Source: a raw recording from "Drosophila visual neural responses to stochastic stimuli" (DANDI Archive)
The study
The authors altered ion channel expression in single cell types of the fruit fly motion-detection circuit, to ask how the timing of excitatory and inhibitory inputs relates to the speed tuning of the direction-selective T4 (light edges) and T5 (dark edges) cells. T4 receives excitation from Mi1 and Tm3 and inhibition from Mi4 and CT1.

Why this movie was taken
It is one of many recordings of Mi1 in the optic lobe of living flies, here a female control with no manipulation listed (Mi1_GC6f); other flies in the set carry RNAi against the calcium channel cacophony in Mi1. Single panel: two-photon fluorescence (930 nm) of GCaMP6f in Mi1, brighter when calcium rises. The session used visual stimuli, but what was shown during this clip and when is not stored. The clip is an excerpt (raw frames 3983-4762 of 11577), 0 to 59.69 s, 195 frames about 0.31 s apart, each averaging 4 raw frames, so faster changes are blurred; times assume 13 Hz (the series header says 3 Hz, taken to be an error). Frames appear already motion-corrected, which can leave jumps or black margins; 1 px smoothing, fixed contrast. Horizontal stripes or uniform flicker are probably stray stimulus light. Scale not recorded; the picture may be rotated or mirrored. The clip was not chosen for its content and may be uneventful.

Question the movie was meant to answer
Does Mi1 calcium fluorescence change over time in a control fly during a visual-stimulus session, and if so where and how fast?

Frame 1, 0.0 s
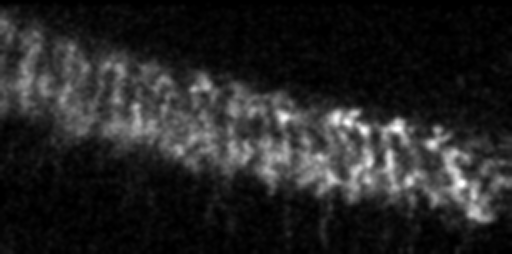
Mi1 is a columnar interneuron of the fly medulla, present once per column, so the population forms a retinotopic map with each cell watching one small patch of visual space. From other work, L1 releases glutamate in the dark, which inhibits Mi1 through the chloride channel GluClα, and GABA acting on Rdl receptors adds to this inhibition, so the switch to light responses is shared among several synapses [PMC6845231]. Light lifts the inhibition, Mi1 depolarizes, and voltage-gated channels such as cacophony admit calcium that drives acetylcholine release onto T4 dendrites in layer M10. GCaMP6f reports that calcium, and this unmanipulated female provides the baseline against which cacophony knockdown can be judged.

Here the arbors of many Mi1 cells line up side by side as a band of repeating columns. Upright neurites join branched tufts at one edge to a denser mesh at the other, and faint thin processes leave beyond the mesh. This layout probably spans the M1 to M5 arbors, with axons heading toward M9/10, though the orientation is not recorded.

The varicosities and tufts are brightest in columns toward the tapering end and dimmer and more diffuse at the opposite end. All columns carry measurable signal, but one frame cannot separate resting calcium from indicator expression, focal depth or an ongoing response. Changes within each column over time will have to decide that.

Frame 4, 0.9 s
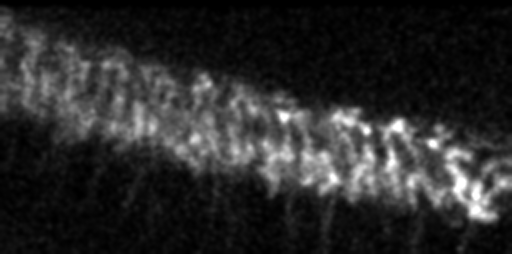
The Mi1 population probably takes in calcium between 0.6 and 0.9 s, along the whole band and not only at the tapering end. The GCaMP6f signal changes little over the first two steps, then climbs within a single 0.3 s step. The gain is about 20% in the tip cell, where tuft, connecting neurite and mesh brighten together, and about 10% in the near columns and at the opposite end. The empty tissue outside the band gains far too little for stray light to account for the rise.

A rise shared by many columns and by several layers fits depolarization spreading through each small neuron and opening calcium channels. If so, a wide part of the visual field may have just become lighter, but the stimulus is unknown. The speed is plausible for GCaMP6f, though frame averaging hides the true onset.

The thin axon-like processes brighten by about 30%, which calcium or a slight focal shift could produce. The arbors as a whole do not become crisper, so better focus is the weaker explanation. A later fall shared across the band, with the arbor shapes unchanged, would favour calcium.

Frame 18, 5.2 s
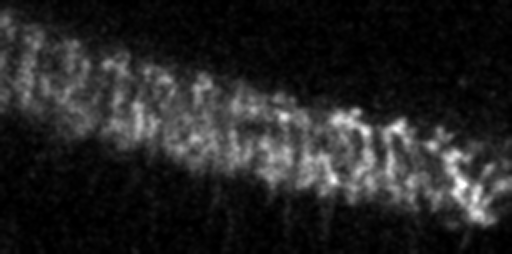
The Mi1 population probably holds its calcium raised for about 3.5 s and then lets it fall within roughly a second. After a small early peak at 0.9 s, the GCaMP6f signal stays on a plateau through 4.3 s, about 10 to 15% above this minute's average, at both ends of the band. It then drops at both ends together: by 5.2 s the opposite end has lost about 12% and the tip cell about 15%. The tip cell wavers by about a tenth on the plateau, with a dip near 3.1 s.

A sustained plateau with a fast end is unlike the passive decay of one brief influx, since GCaMP6f usually falls within about a second once calcium is cleared. It suggests input that stays on, keeping channels open, and then stops so that pumps and exchangers win. Mi1 is known to answer a sustained light step with a peak that settles to a plateau within 2 s [PMC6845231].

Fine neurites sharpen and blur between frames, so focus adds fluctuations such as the dip and recovery near 3.7 s. The shared end of the plateau, with the main arbor shapes persisting, is harder to explain that way.

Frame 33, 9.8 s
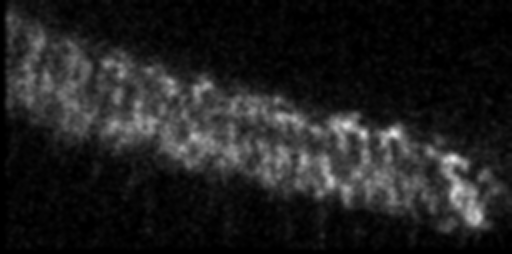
The Mi1 population completes its fall by about 5.8 to 6.5 s and then stays at low calcium through 9.8 s. The GCaMP6f signal averages roughly 7% below this minute's mean, at the opposite end as well as near the tip, which fits channels left mostly closed after the earlier input ended. No new response interrupts this low period.

On top of that steady low level, changing depth alters which part of each arbor is seen. The forked tuft beside the tip column fades around 7.4 to 8.3 s, returns at 9.2 s and is largely lost by 9.8 s. The upright neurites of neighbouring columns also blur and resharpen. Calcium clearance should dim a branch without repeatedly altering its outline, and the blank margin at 9.8 s shows that the tissue had shifted. Muscle contractions or hemolymph pumping in the living fly may have moved the brain, though neither is seen.

The signal that remains in all columns fits resting calcium plus indicator expression. Mi1 is thought to signal largely with graded voltage, so small responses could still be hidden under this motion.

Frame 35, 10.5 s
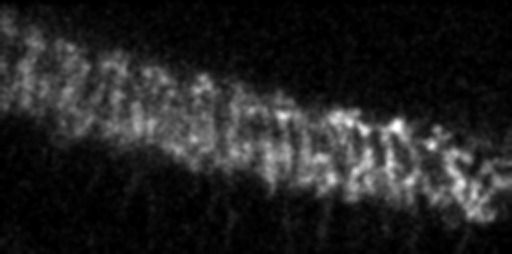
The Mi1 arbors near the tapering end come back into the imaging plane, probably as the brain settles after the displacement at 9.8 s; a calcium response is not needed to explain this. At 10.2 s the forked tuft beyond the tip column begins to reappear and axon-like processes below the mesh become visible. By 10.5 s neighbouring columns show crisp neurites joining tuft to mesh, and small varicosities stand out beside the tip column. Calcium entry would brighten existing branches, whereas here new outlines emerge from haze and the tip cell's own arbor looks thinner and somewhat dimmer.

The brightest varicosity also gains signal, so a small calcium rise under the motion remains possible. Columns at the opposite end stay near the level they had at 9.8 s.

This is a useful contrast with 0.9 s. Here a change of depth sharpens outlines near the tip and leaves the far columns alone, whereas the earlier rise lifted columns along the whole band without making the arbors crisper.

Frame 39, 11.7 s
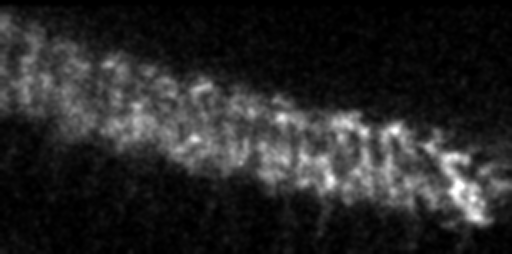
The Mi1 population probably takes in calcium again between 11.1 and 11.7 s. The tip cell gains most, but columns along the whole band brighten with it: about 15% at the first 0.3 s step for the band as a whole, and by 11.7 s about 14% at the opposite end and close to 40% in the tip cell. The tip arbor brightens from the hooked outer branch to the inner terminal tuft.

At 11.4 s the neighbouring neurites are still traceable and the tip cell keeps much the same outline, so refocusing explains that step poorly. By 11.7 s the neighbours' neurites have blurred and dimmed slightly, so the plane has shifted and may now cut more of the tip cell; part of its larger gain is probably positional.

A rise shared by many columns fits a wide-field change in input, such as lightening over a large area that relieves inhibition of many Mi1 cells at once. The stimulus remains unknown. It begins about 10.5 s after the rise at 0.9 s. If the cause is again sustained input, the signal should hold for seconds and then fall in all columns together.

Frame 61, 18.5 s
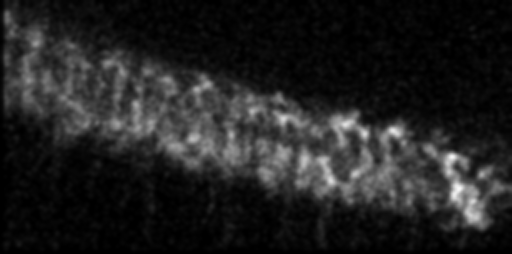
The Mi1 population probably holds raised calcium until about 14.5 s, clears it by 15.7 s and stays low to 18.5 s. Its GCaMP6f signal is roughly 10% higher from 11.4 to 14.5 s than afterwards, and the fall takes about a second at both ends of the band. This second plateau ends about 10 s after the first one did, as its rise came about 10.5 s after the first rise. The timing suggests an input that alternates every few seconds. In other work, 5 s of light alternating with 5 s of dark makes Mi1 calcium rise to a peak and hold a plateau [PMC6845231], but what this fly saw is unknown.

Focus changes ride on top. The tip cell's inner tuft looks narrow and branched in some frames and broad in others, as at 17.2 and 18.5 s, which fits the plane cutting different depths of one arbor. By 18.5 s neurites near the tip have lost contrast while several columns toward the opposite end look better defined, and a blank margin marks displaced tissue. The curved medulla may be tilting or moving in depth. Such shifts last a frame or two and would not by themselves lift and lower every column for seconds.

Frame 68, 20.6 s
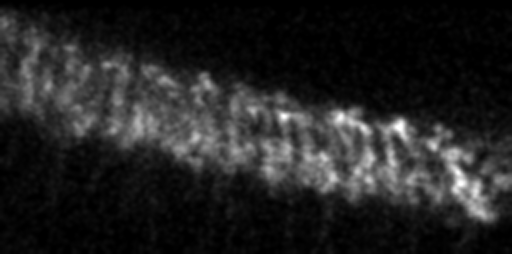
The Mi1 cells near the tip mostly return to the imaging plane, while the population may begin a slow, small gain in calcium. The tip-side upright neurites reappear by 18.8 s, linking outer varicosities to the inner mesh, and stay traceable through most frames to 20.6 s. That recovery of outlines reflects position.

Under it, the GCaMP6f signal of the whole band drifts up by about 7 to 10% between 18.5 and 20.3 s, and columns at the opposite end share it. A drift this gradual lacks the abrupt onset of 0.9 and 11.4 s, so a returning plane could contribute as much as calcium.

The tip cell's middle and inner arbor looks brightest at 20.3 s, then thinner at 20.6 s as its hooked outer branch loses definition. That is a single-frame fluctuation with a change of outline, so a small calcium transient is possible but unproven. At 18.8 and 20.3 s the tip tuft is thick while neighbouring neurites are clear, so the columns may shift in depth differently.

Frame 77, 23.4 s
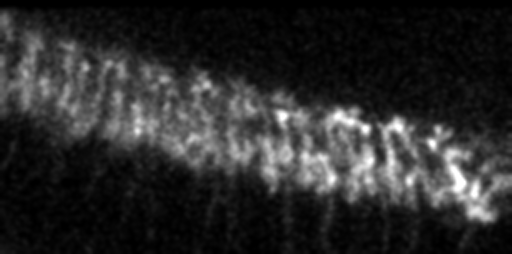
The Mi1 population probably raises its calcium for a third time, climbing unevenly from 20.9 to a peak at 23.4 s. The GCaMP6f signal gains about 14% at the opposite end, 13% in the near columns and nearly 25% in the tip cell, and the band reaches its highest level so far. Because neighbours, axon-like processes and far columns rise together, this is a population response and not a gain in one varicosity.

The climb takes about two seconds, slower than at 0.9 or 11.4 s. Small steps at 22.5 and 23.4 s, with a dip at 22.8 s, could be separate increments of input or changes of depth laid over a steady rise.

The useful comparison is between 20.9 and 23.4 s, when neurites are similarly traceable. An oblique neurite beside the tip cell is clear at 22.5 and 23.4 s but mostly missing at 20.9 s, so the plane is not identical. The tip cell's mid-arbor varicosity may therefore owe some of its extra brightness to better centring, while the rise across the whole band is better explained by calcium.

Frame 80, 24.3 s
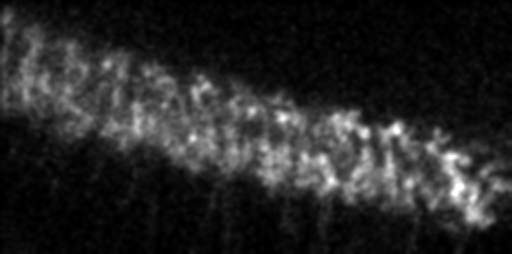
The Mi1 population probably begins to clear its calcium, as the signal that peaked at 23.4 s falls by about a tenth by 24.3 s. The near columns and the tip cell each lose about 12% between 23.7 and 24.3 s; the opposite end has slipped about 7% since its 23.4 s peak, most of it by 23.7 s. Channels closing while pumps and exchangers remove calcium could produce this pace.

Depth changes also act near the tip, so the local part of the loss is mixed. The tip cell's mid-arbor swelling narrows by 24.0 to 24.3 s while the same cell's hooked outer branch becomes thicker and brighter at 24.3 s. One shared loss of calcium should not lower one part of a small arbor as another rises, so a tilted or shifted plane is simpler for that redistribution.

The neighbouring column agrees. Its oblique neurite is traceable at 23.7 s, broken at 24.0 s and mostly lost at 24.3 s, when the forked tuft also fades, yet its outer varicosity remains bright. If the calcium reading is right, the whole band should continue down to its earlier low level even when neurites are crisp again.

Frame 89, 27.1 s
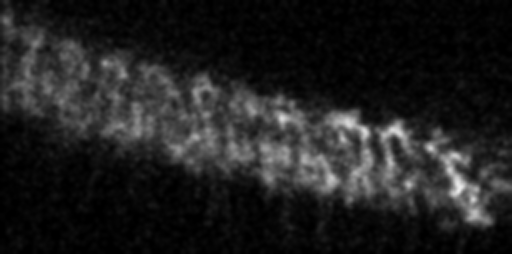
The Mi1 population probably finishes clearing calcium by about 25.8 s and returns to a low level. The GCaMP6f signal drops roughly 15% from 24.3 s, at the opposite end as much as near the tip, and at 26.5 s it is still low although neighbouring neurites are crisp. Blurring therefore does not explain the loss, and the test set at 24.3 s is met.

This is the third rise and fall of the whole band, and the falls come near 5, 15 and 25 s. A repeat of about 10 s is hard to obtain from random brain movement and suggests that an outside event, probably a slowly alternating visual stimulus, is driving many columns together. A fly's own rhythm of movement or arousal is not excluded.

Depth still alters the shapes. The tip cell's inner tuft opens into separate branches at 26.2 to 26.5 s and looks more compact at 27.1 s. By 27.1 s the neighbour's varicosity has thinned into an arch with two clear limbs and the inner mesh near the tip is fainter, so part of that last drop is positional.

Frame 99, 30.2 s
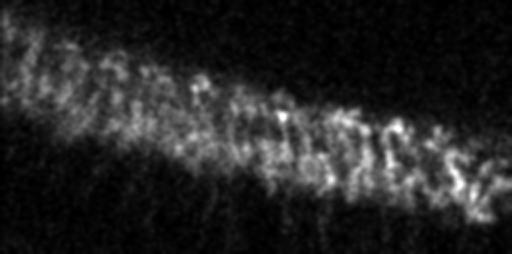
The Mi1 population stays at low calcium until about 29.5 s, then probably starts to take it in again by 30.2 s. From 27.4 to 29.5 s the band's GCaMP6f signal lies about 7% below this minute's average. Between 29.5 and 30.2 s it gains about 9% at the opposite end, 10% in the near columns and 15% in the tip cell, with the axon-like processes brightening too. The timing fits the repeat of about 10 s seen in the earlier rises and falls.

Focus shapes the rest. At 27.7 s the tip cell's mid-arbor and the neighbour's outer varicosity become compact and bright along with crisper neurites, but the band sinks back at 28.3 to 29.5 s, so that brief gain looks positional. Between 28.6 and 29.5 s the tip cell and several upright neurites dim or blur, then sharpen and brighten at 30.2 s. A returning plane probably adds to the gain near the tip; it explains the far columns' share less easily.

A varicosity several columns from the tip cell is a bright point at 30.2 s, yet the thin neurite beneath it also emerges, so better centring may explain much of that local gain.

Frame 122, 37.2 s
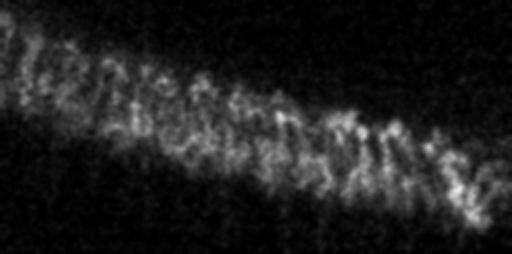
The Mi1 population probably holds raised calcium from about 30.5 to 34.5 s and then clears it within about a second. The GCaMP6f signal climbs to a peak near 33 s, about 15% above this minute's average. It drops by 35.4 s in every part of the band, with the opposite end among the first to reach its low level. This is a fourth rise and fall, with the fall near 35 s, again about 10 s after the last.

Focus does not explain the loss. By 36.0 s the tip cell's hooked branch and the neighbours' arches keep nearly the same crisp shape yet are dimmer, as expected if channels close and pumps outpace influx. The tip cell's outline blurs at 33.8 s and sharpens again without ending the plateau. The axon-like processes fade with the rest, which falling calcium can also produce.

The further loss by 37.2 s probably includes displacement: the tip cell's outline softens and the inner mesh beside it dissolves, while several columns toward the opposite end still show clear neurites. Sampling different depths across a curved or tilting medulla could explain that difference in sharpness.

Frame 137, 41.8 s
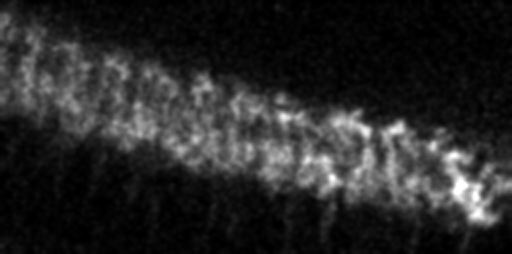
The Mi1 population probably takes in calcium again, weakly, between 41.2 and 41.8 s, with the tip cell gaining most. The tip cell's hooked branch, mid-arbor and inner tuft brighten together by nearly 30% in about 0.6 s, while columns in the middle of the band and the near columns gain about 16% and the opposite end about 11%. Whole-arbor brightening fits depolarization opening calcium channels, at a speed GCaMP6f can follow. Yet the tip arbor also broadens and the neighbour's upright neurite blurs, so the plane has moved and part of the tip cell's larger gain is probably positional.

Before that, the population is at low calcium. At 38.2 s the whole band, tip cell included, is at its dimmest so far although the neighbours' neurites are crisp, which blurring cannot explain. Signal then recovers gradually by 39.4 to 40.0 s as neurites and axon-like processes emerge, a recovery that position and calcium may share.

The earlier shared rises were under way by 0.9, 11.4, 21 and 30.2 s. This one arrives in the same part of the repeat but later and less cleanly, so the response is weaker or more obscured by movement.

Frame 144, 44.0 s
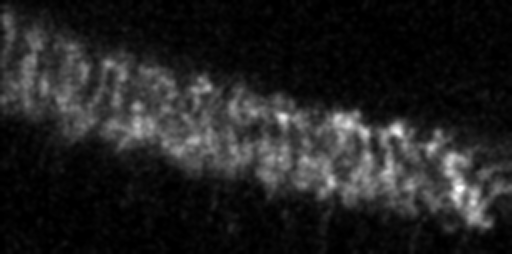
The Mi1 population fluctuates without holding the level reached at 41.8 s, so this raised period is weak and broken. The GCaMP6f signal falls to near average by 42.5 s in the tip cell and across the band, rises a little at 43.7 s at both ends, and drops again at 44.0 s. The earlier raised periods held for about three to four seconds; input may be weaker now, or movement may be masking a plateau.

The first loss has a speed compatible with channels closing while pumps and exchangers remove calcium. The neighbours' upright neurites become crisper over the same step, so simple blurring does not explain it. Yet the tip arbor also narrows, and its mid-arbor stays bright at 42.2 s and again at 43.7 s, so the plane probably cuts a different depth of that cell.

By 44.0 s the tip cell, neighbouring neurites, inner mesh and axon-like processes all fade or soften together, which favours displacement over a second fall in calcium. Columns toward the opposite end also lose some signal, though a few keep their definition, consistent with uneven movement across the medulla.

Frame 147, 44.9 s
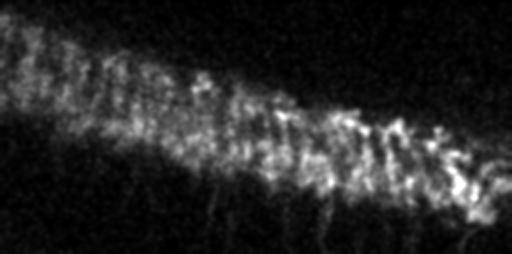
The Mi1 cells near the tapering end probably first return to the imaging plane, then may take in calcium together. By 44.6 s the tip cell's hooked branch narrows into a crisp outline, a small inner varicosity in the gap beside the neighbouring column becomes compact, and axon-like processes emerge, all without a large gain in the tip cell's peak brightness; that is refocusing.

The step to 44.9 s differs. The tip cell's hook, mid-arbor and inner tuft brighten along with the neighbours' arches and neurites, while most outlines barely change. Depolarization shared by adjacent columns could open calcium channels this way, much as suggested at 0.9 s. The axons brighten too, which either calcium or better focus could produce, and the mid-arbor swelling broadens. Columns at the opposite end lose definition, so the medulla is probably still tilting. Dimming within about a second, with the axons still sharp, would favour calcium.

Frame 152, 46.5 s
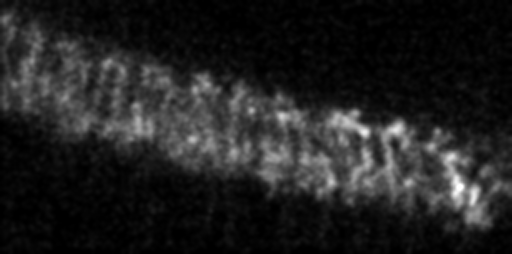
The Mi1 cells near the tapering end and in the middle of the band probably clear calcium, which supports 44.9 s as a response shared by several columns. The tip cell's hook, the neighbours' arches and the inner mesh dim together over about 0.6 s, a speed GCaMP6f can follow as channels close and pumps remove calcium. Blurring contributes at 45.5 s, when the upright neurites soften. By 46.2 s, however, those neurites and arches are crisp again, with nearly their 44.9 s outlines, yet the mesh and varicosities do not regain their earlier brightness.

The test I set is only half met, because the axon-like processes fade by 45.2 s and are almost gone by 46.5 s. Falling calcium could sink such thin axons into the background, but so could their leaving the imaging plane.

The opposite end, which hardly rose at 44.9 s, holds steady to 46.2 s and then loses about 7% by 46.5 s. The fall near 45 s comes where the repeat of about 10 s predicts it, after those near 5, 15, 25 and 35 s, so it is probably the end of a weak fifth raised period.

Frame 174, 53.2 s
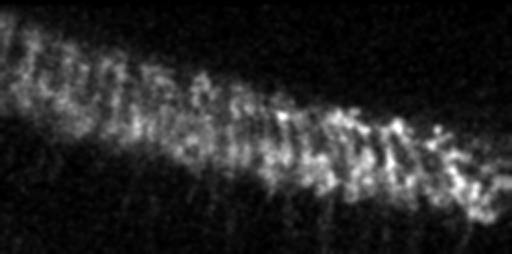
The Mi1 population probably takes in calcium together between 52.3 and 53.2 s, after an earlier partial recovery. From 46.8 to 48.3 s the band is low; from 48.6 to 51.7 s it sits about 7% higher, close to this minute's average, before a dip at 52.3 s. During that stretch neurites alternately sharpen (48.9 and 51.1 s) and soften (50.5 and 51.7 s), so the modest early gain cannot be assigned firmly to calcium.

The step by 53.2 s is clearer. Compared with 52.3 s the near columns, their inner mesh and the tip cell each gain about a quarter, and the opposite end about 14%, while off-tissue background gains too little to be the cause. Depolarization opening calcium channels in many columns would produce this.

At 48.6 s the arches had similar outlines, yet the mesh was dimmer by about 12%. The axon-like processes were fainter then too, so the two planes are not an exact match, and the forked tuft now ends in a more compact knob. Focus may add to the gain near the tip. A fall shared across the band, with these outlines preserved, would support calcium.

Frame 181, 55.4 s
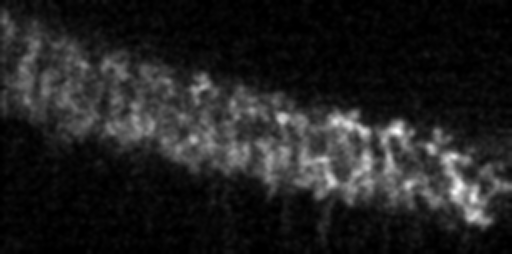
The Mi1 population probably keeps raised calcium, with one interruption, until 54.5 s and then clears it. The GCaMP6f signal dips at 53.8 s, returns at 54.2 to 54.5 s to its highest level of this raised period, and falls by about 17% by 55.4 s. The opposite end follows the same course, and the tip cell peaks at 54.5 s. The dip could be a brief lapse of input or a change of depth: the forked tuft's outer knob fades by 53.8 s and never regains its compact form, so the plane did change. At 54.2 s neurites blur although the signal is rising, which better focus cannot explain.

By 54.8 s the arch and upright neurite beside the tip cell are crisp, close to their 53.2 s outlines, while the mesh is already slightly dimmer. By 55.4 s the tip cell, the mesh and columns toward the opposite end have all lost signal, with no marked loss of sharpness overall. Channels closing while pumps and exchangers remove calcium explain that wide loss better than displacement, though both could contribute.

The fall comes near 55 s, about 10 s after the one near 45 s.

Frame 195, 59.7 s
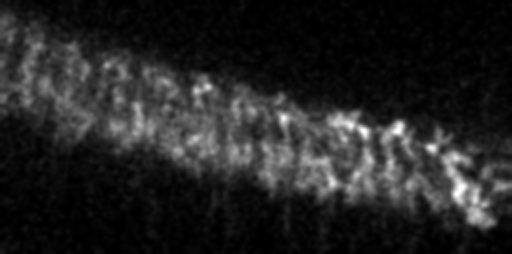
The Mi1 population stays at low calcium from about 56 to 58.2 s, slips out of the imaging plane at 59.1 s, and returns with a possible new rise at 59.4 s. From 56.0 to 58.2 s arches and upright neurites stay traceable while the band lies below this minute's average in nearly every frame. At 59.1 s these fade while the tip cell's inner arbor swells into a broad mass, the signature of a different depth being cut.

By 59.4 to 59.7 s the old outlines return, and the band, opposite end included, is more than 10% brighter than at 58.2 s. The next raised period may be starting, but refocusing also acts, the inner mesh gains less by 59.7 s, and the clip ends before any plateau can be tested.

Across this minute the whole band rises and falls about every 10 s: clearly at 0.9 to 4.3, 11.4 to 14.5, 21 to 24 and 30.5 to 34.5 s, more weakly at 41.5 to 45.2 and 53.2 to 54.8 s. Frames with matching arbor structure still differ by about 13% between raised and low phases, so depth alone does not explain it. A slowly alternating visual stimulus is the probable driver, although its timing is not stored.

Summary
Mi1 cells tile the medulla, one per column, so their arbors form a retinotopic band. From other work, light relieves glutamatergic and GABAergic inhibition [PMC6845231], Mi1 depolarizes, and channels such as cacophony admit calcium that drives acetylcholine release onto T4. GCaMP6f reports that calcium.

Here the whole band, from tapering tip to opposite end, rose and fell together about every 10 s. Signal was raised at 0.9 to 4.3, 11.4 to 14.5, 21 to 24 and 30.5 to 34.5 s, and more weakly at 41.5 to 45.2 and 53.2 to 54.8 s. Falls came near 5, 15, 25, 35, 45 and 55 s, mostly within one to two seconds. The raised half exceeded the low half by about 10 to 20% in the first four cycles and 5 to 10% in the last two. Probably calcium entered and was cleared in many columns at once. Brain movement added brief changes of depth, as at 9.8, 18.5 and 59.1 s, when neurites and axon-like processes blurred or vanished. By 59.7 s the arbors largely resembled those at 0 s.

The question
Yes: Mi1 fluorescence changes over time, across all visible columns, with a repeat of 10 s that accounts for more than half of the band's variation. Swings about the mean are roughly 5 to 10% along most of the band and up to about 15% near the tip, and columns peak within about half a second of one another. Some onsets, at 0.9 and 11.4 s, take one 0.3 s step; the third climbs over seconds. Frames with matched arbor structure still differ by about 13% between raised and low phases, and tissue-free areas change far too little for stray light, so calcium is the best explanation, with depth contributing. Four other control recordings also repeat at 10 s, which points to a shared stimulus schedule. Light and dark alternating every 5 s, used in other Mi1 work [PMC6845231], would fit, but stimulus times are not stored, so which half was light is a guess. All times depend on the assumed 13 Hz. Frame averaging hides faster kinetics.

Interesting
First, the response weakened after 40 s, from clear plateaus to broken ones. Adaptation, a change of stimulus or more movement could each cause this. Confidence is low. Stimulus records and volumetric imaging with a calcium-insensitive red marker would separate them.

Second, columns near the tapering end were brighter and swung more than the rest, and the arbor at the tip, treated here as one cell, gained most at 11.7 and 41.8 s. The differences are secure, their cause is not: regional input, indicator expression or plane angle could produce them. Mapping receptive fields, and comparing GCaMP with the red marker across the band, would test this.

Third, one recording with cacophony knockdown in Mi1 showed little 10 s repeat, whereas all five control recordings, this one included, showed it. That would fit cacophony carrying much of the calcium response, but a single clip may differ in stimulus, plane or fly. Aligning many flies of each genotype to stimulus times would decide it.

